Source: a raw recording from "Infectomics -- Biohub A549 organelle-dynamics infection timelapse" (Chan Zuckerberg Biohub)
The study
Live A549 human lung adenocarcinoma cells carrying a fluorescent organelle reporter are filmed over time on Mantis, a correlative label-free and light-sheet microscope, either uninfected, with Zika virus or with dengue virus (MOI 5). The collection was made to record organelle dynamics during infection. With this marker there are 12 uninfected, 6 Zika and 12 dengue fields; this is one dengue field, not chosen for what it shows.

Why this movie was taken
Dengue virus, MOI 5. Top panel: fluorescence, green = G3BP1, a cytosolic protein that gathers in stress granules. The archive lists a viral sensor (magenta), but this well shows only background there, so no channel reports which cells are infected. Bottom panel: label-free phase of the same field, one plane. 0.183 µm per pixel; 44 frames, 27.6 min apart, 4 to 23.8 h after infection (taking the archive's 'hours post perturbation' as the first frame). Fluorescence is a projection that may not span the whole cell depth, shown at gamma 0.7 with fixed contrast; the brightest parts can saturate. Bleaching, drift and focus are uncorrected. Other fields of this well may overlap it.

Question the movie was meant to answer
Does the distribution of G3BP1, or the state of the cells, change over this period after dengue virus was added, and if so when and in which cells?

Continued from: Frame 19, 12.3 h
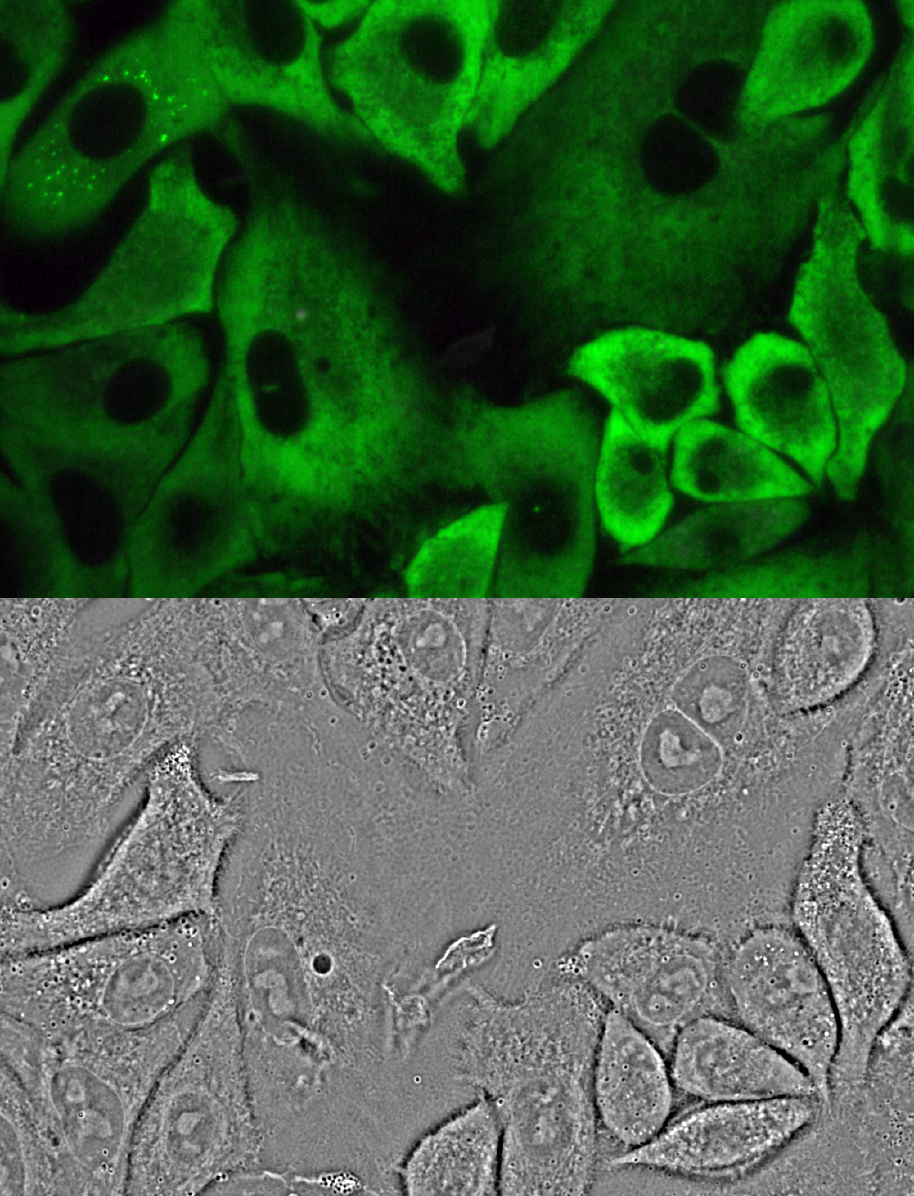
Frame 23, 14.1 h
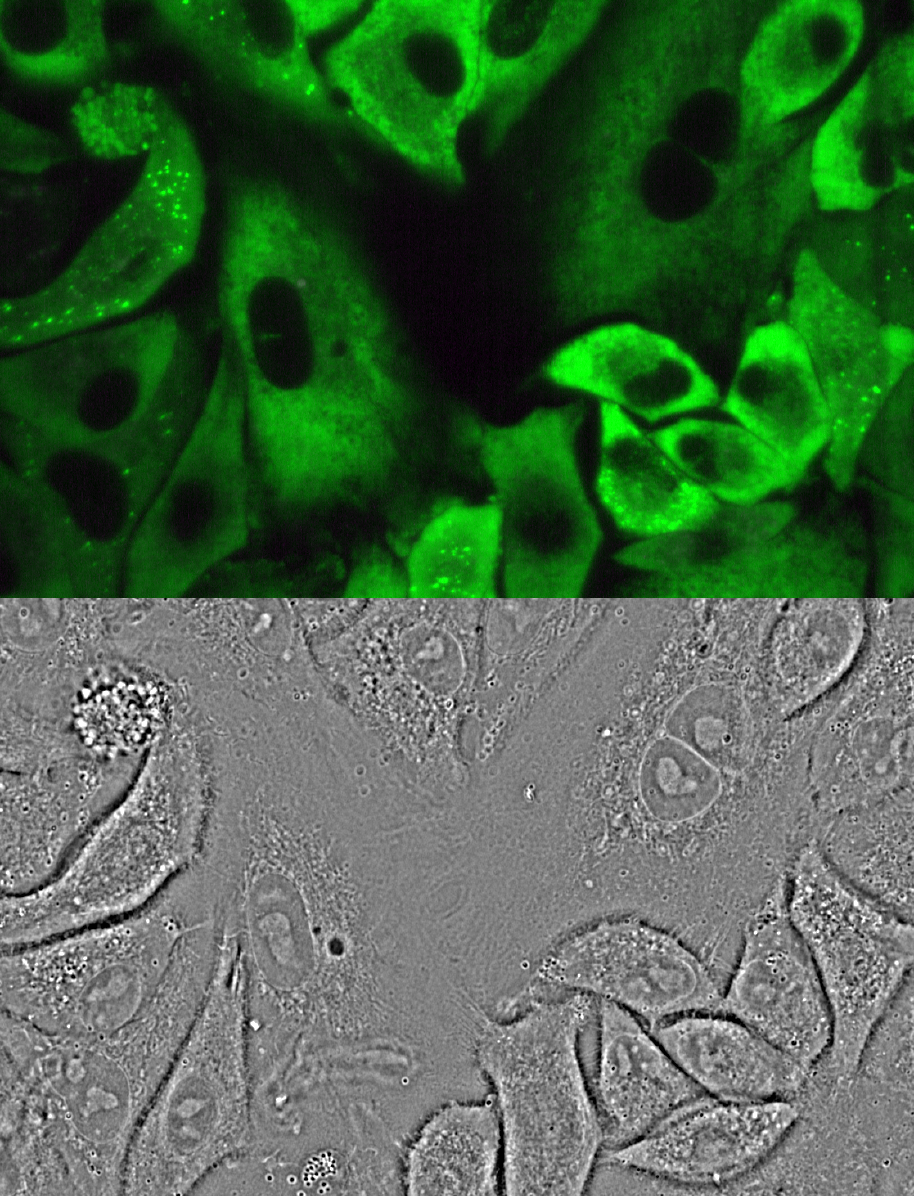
G3BP1 condensation now spreads from one cell to several, while the first responder dies. By 13.2 h that cell keeps only a few faint puncta, so most of its granules dissolved, perhaps as translation recovered or failing cell physiology dispersed them. By 13.7 h it has collapsed into a sphere of blebs, probably apoptosis; one case cannot show that the granules caused it.

At 13.2 h puncta appear in the cell beneath it, the upper cell beside it, the tall cell beside the bright daughters and a cell at the lower edge. Dim lower-left cells follow by 13.7 h, and one bright daughter fills with perinuclear granules by 14.1 h. The other three daughters, its sister among them, stay diffuse, as do the round and very spread cells. Staggered onsets fit individual cells crossing a dsRNA-sensing threshold, through PKR or RNase L, as viral RNA accumulates, but the near-simultaneous group also allows a shared stress. Uninfected fields show no comparable rise, which makes imaging alone an unlikely trigger.

The nuclear dot vanishes, as expected for a closing fold.

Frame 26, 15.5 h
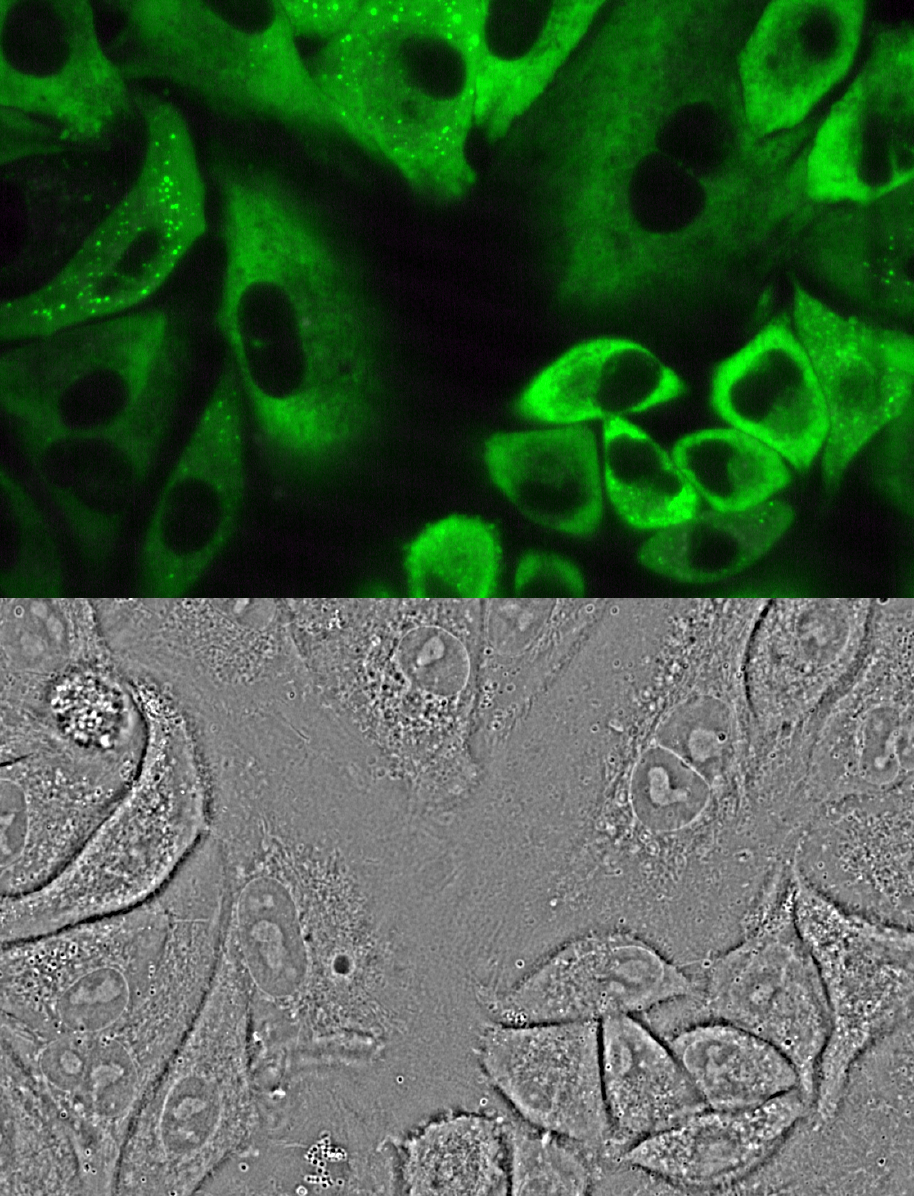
Cells now diverge between cell division, new granule assembly and granule loss. The dim cell left of the bright daughters is an elongated spread cell at 14.1 h. It rounds by 14.6 h with a thin G3BP1-poor band across its middle, probably metaphase chromosomes, and by 15.1 h it is two daughters that exclude G3BP1 from re-forming nuclei. Its G3BP1 stays diffuse throughout, so the cell cycle continues beside stressed neighbours.

The top-centre cell condenses G3BP1 between 15.1 and 15.5 h, again within one interval. Finer puncta appear in the tapered lower-left cell and the dim cell below the bright daughters, though a focus shift may help reveal these. The granule-bearing left cell and bright daughter keep theirs, while the paler lower-left cells largely lose their puncta, suggesting transient stress in some cells.

The lower-edge responder rounds up with a ruffled, knobbly margin by 15.1 h, and its granules fade by 15.5 h. This does not show that it is dying: compact cells with similar margins survive for hours in uninfected fields, and the first responder was still flat and smooth-edged one interval before it collapsed.

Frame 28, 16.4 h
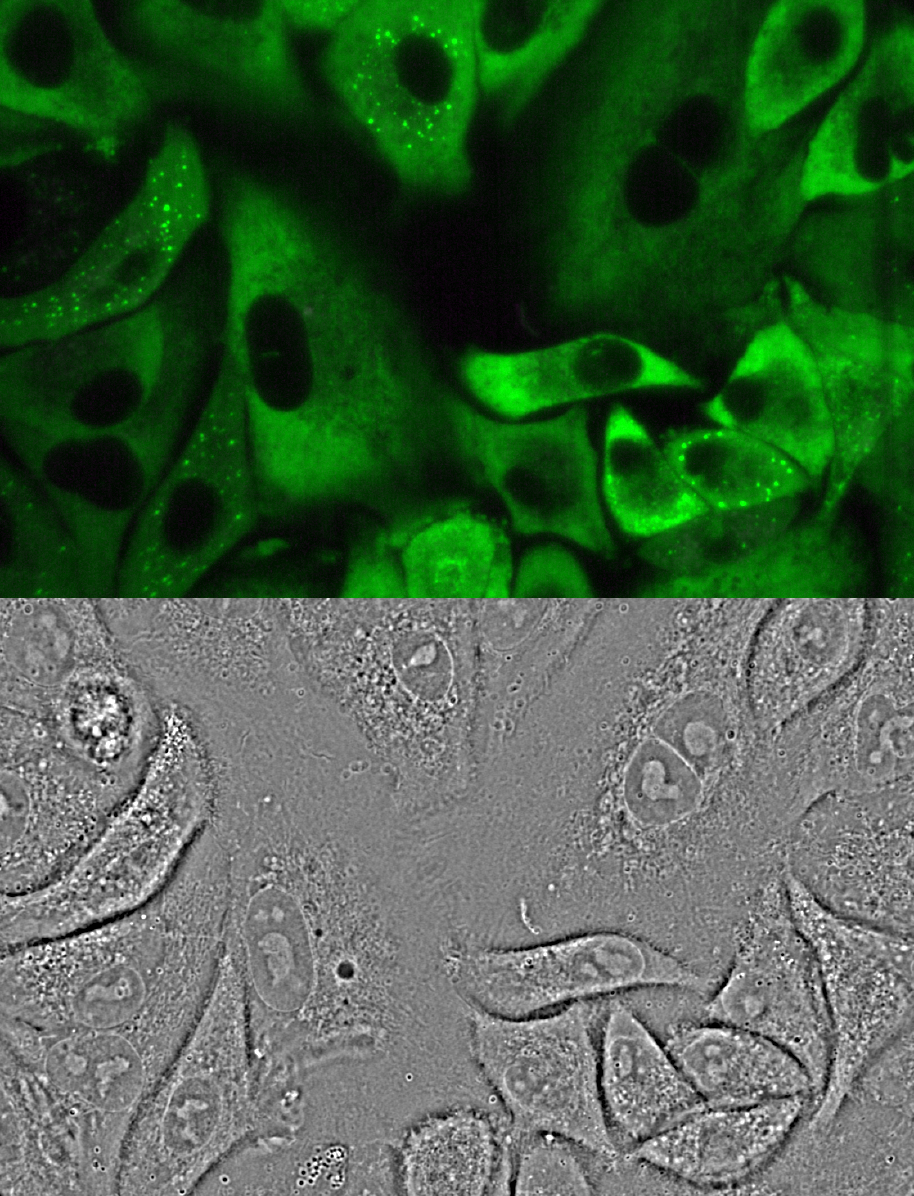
A second bright daughter now mounts a granule response. The lens-shaped cell, sister of the granule-bearing wedge-shaped daughter, has nearly smooth G3BP1 at 16.0 h, but by 16.4 h discrete puncta line its cytoplasm, again within one interval, as expected of a switch-like response. The two sisters, born by 11.4 h, thus respond about 2.3 h apart. The wedge-shaped daughter's perinuclear clumps meanwhile become finer and less distinct, probably through partial dissolution, so the pair are out of phase. The upper and right-hand bright daughters remain diffuse.

In the top-centre cell, scattered puncta give way to a cluster around the nucleus. Granules may be moving inward along microtubules and fusing while peripheral ones dissolve, although a focus change could hide some. The tapered lower-left cell's puncta sharpen and persist, strengthening the case for real condensation there.

The lower-edge responder stays compact and knobbly without collapsing, so granule loss has not yet led to visible death. The upper bright daughter elongates into the gap, so motility continues without visible granules.

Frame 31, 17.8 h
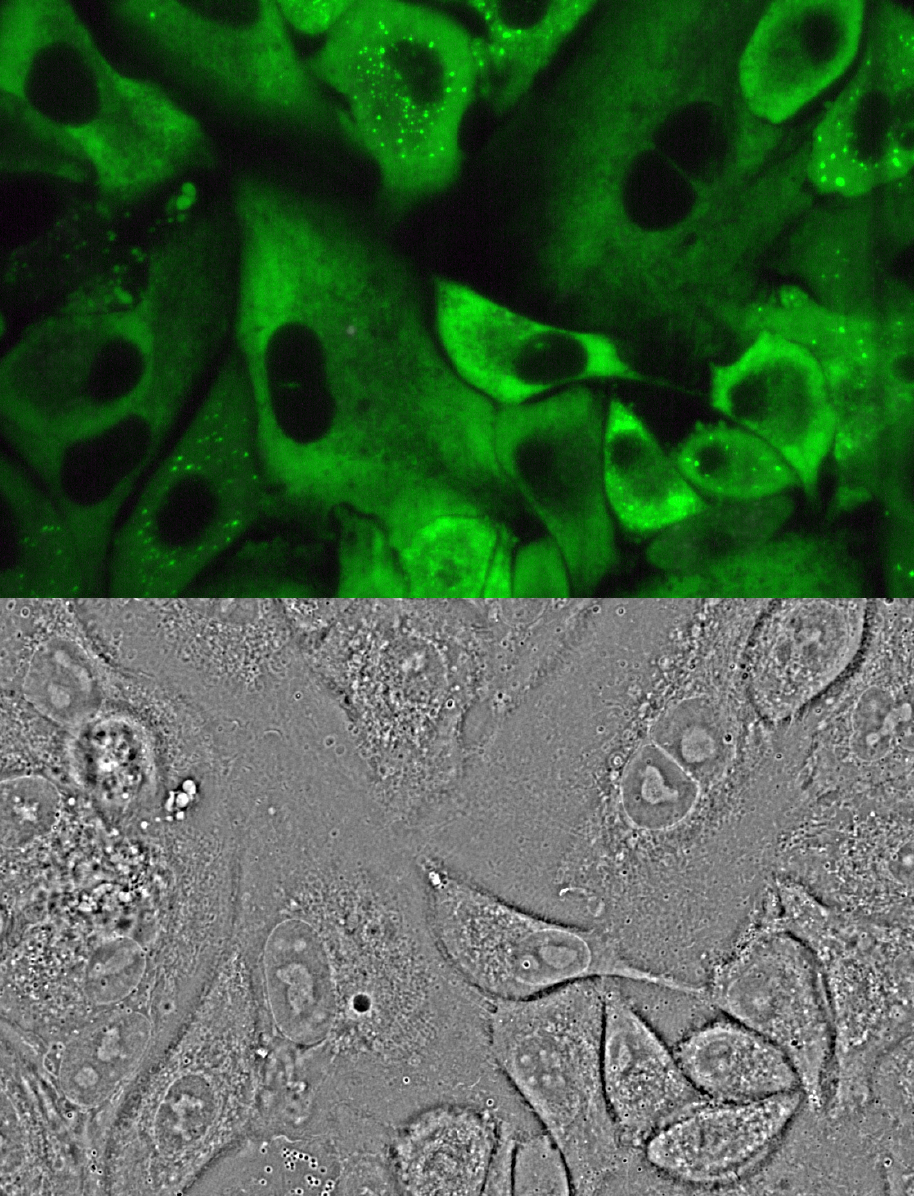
A second granule-bearing cell dies, while new cells start assembling granules. The left responder, elongated and attached at 16.4 h, contracts into a mass of blebs by 16.9 h, with puncta still visible. By 17.8 h it is collapsed debris with little G3BP1, probably because its membrane ruptured and cytosolic protein leaked out. Blebbing suggests apoptosis passing into lysis, though another lytic death is possible. Unlike the first responder, it did not visibly clear its granules first, so granule loss is not a necessary step before death. Neighbours spread toward the vacated space.

By 17.8 h, the right-edge cell that was smooth at 17.4 h holds large granules, and puncta also appear in the cell right of the top-centre responder. The tall cell beside the right-hand bright daughter still carries the fine puncta it gained at 13.2 h, so its response is long-lasting rather than new. The lens-shaped daughter loses most of its puncta and gains a bumpy margin, while its wedge-shaped neighbour keeps fine ones. The upper bright daughter crawls on, trailing a long tail, with G3BP1 still diffuse.

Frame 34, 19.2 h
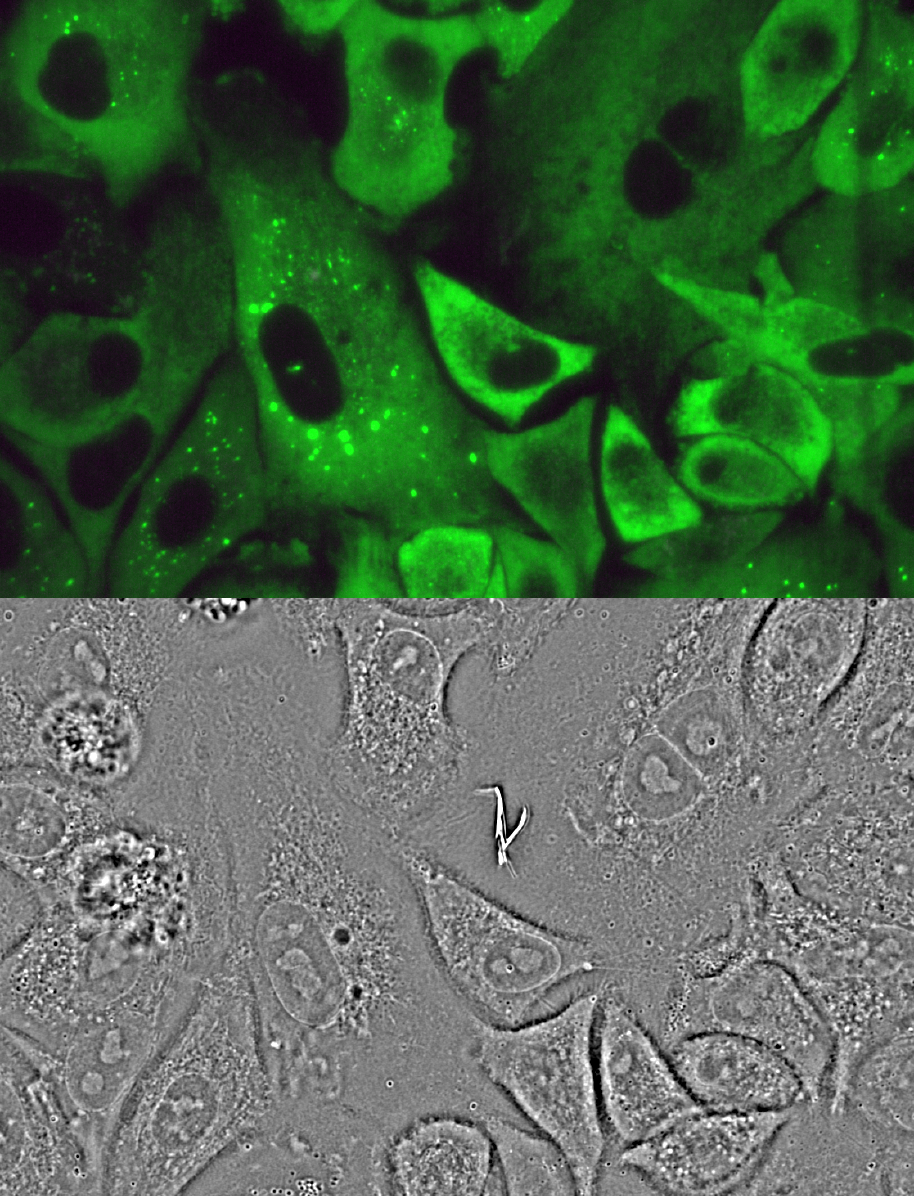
The round spread cell, diffuse until now, abruptly mounts a granule response. Its G3BP1 is smooth at 18.3 h, but by 18.7 h granules fill the cytoplasm on both sides of the nucleus. They are larger than the first responder's, about 0.9 against 0.65 µm, closer to classical stress granules. By 19.2 h they are somewhat fewer but not measurably larger, so some are probably dissolving rather than fusing. The far upper-left cell also gains puncta from 18.3 h. Onset late in the movie fits slow viral RNA build-up and dsRNA sensing, but infection remains unreported.

The wedge- and lens-shaped daughters return to diffuse G3BP1, and the lens-shaped cell's bumpy margin smooths. Its granule response thus looks reversible, and a rough margin does not always precede death. The top-centre and right-edge cells' granules also dwindle, perhaps as translation recovers.

The upper cell that gained puncta at 13.2 h, with only a few faint ones left at 17.8 h, vacates its area by 18.3 h, and a blebbed mass appears at the top edge. This earlier responder probably died, though mostly out of view. The upper bright daughter retracts its tail.

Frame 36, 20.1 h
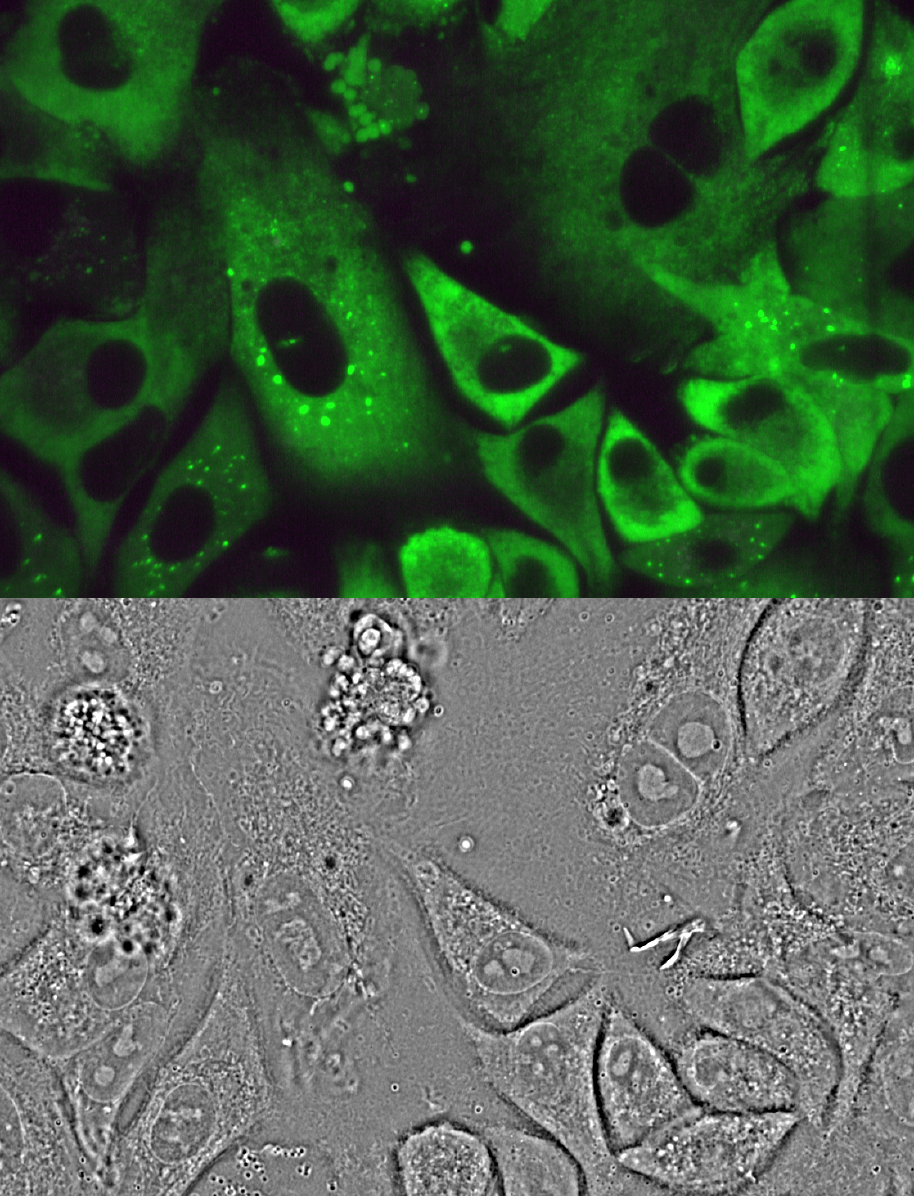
The top-centre responder dies, another death after visible granules and probably the fourth. It is spread, with an intact nucleus and only a few granules, at 19.2 h. By 19.7 h it has contracted into blebs that still hold G3BP1, and by 20.1 h it is a smaller, fragmented mass. G3BP1-bearing bodies nearby are probably shed blebs. This looks apoptotic, and the retained G3BP1 argues against immediate rupture. I had suggested its dwindling granules might mean translation was recovering; death makes that less likely, because granules can also disperse as a cell fails.

In the round spread cell, granules still crowd the cytoplasm at 19.7 h but mostly persist as larger bodies beside the nucleus by 20.1 h, consistent with small ones dissolving. The far upper-left cell loses its puncta but stays spread.

Meanwhile, puncta become clear by 19.7 h in the forked processes above the overlapping bright cells and persist. A cell newly arrived from the right edge overlaps the tall earlier responder here, so which of them owns the puncta is uncertain. The tapered lower-left cell retains its own. The very spread cell stays diffuse, so responses remain unsynchronised.

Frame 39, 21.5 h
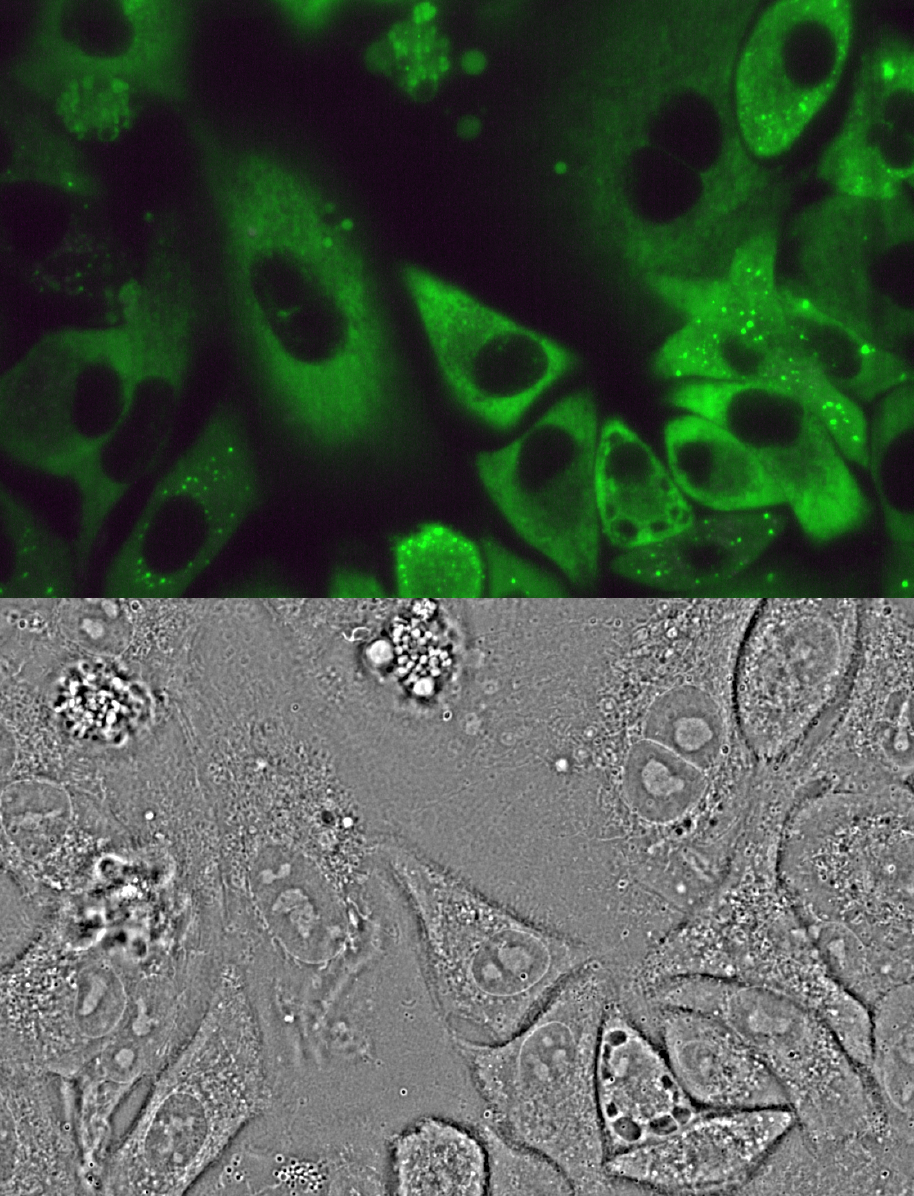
The wedge-shaped bright daughter, which held granules from 14.1 h and had cleared them by 19.2 h, now fills with vacuoles, a different change from granule assembly. Its G3BP1 is smooth at 20.6 h, but a few G3BP1-free holes open at its base by 21.0 h, and by 21.5 h large phase-dark vacuoles ring its edge. They could be swollen ER, endosomes or macropinosomes. In other work the related Zika virus causes massive ER-derived vacuolation (reviewed in PMC6971992), but nothing here identifies the membrane or links it to infection. The cell remains attached, with its nucleus still visible.

The round spread cell loses most granules by 20.6 h and is diffuse by 21.0 h while staying spread with an intact nucleus, so its response lasted about two hours. Recovered translation or virus-driven disassembly could explain this.

Puncta around the forked cell multiply and extend into a tail, but two cells with separate nuclei overlap there, so the tail may belong to either. The oval upper-right cell, smooth at 21.0 h, holds puncta by 21.5 h. The compact lower-edge responder also regains bright puncta, suggesting a second round of condensation. The very spread cell remains diffuse.

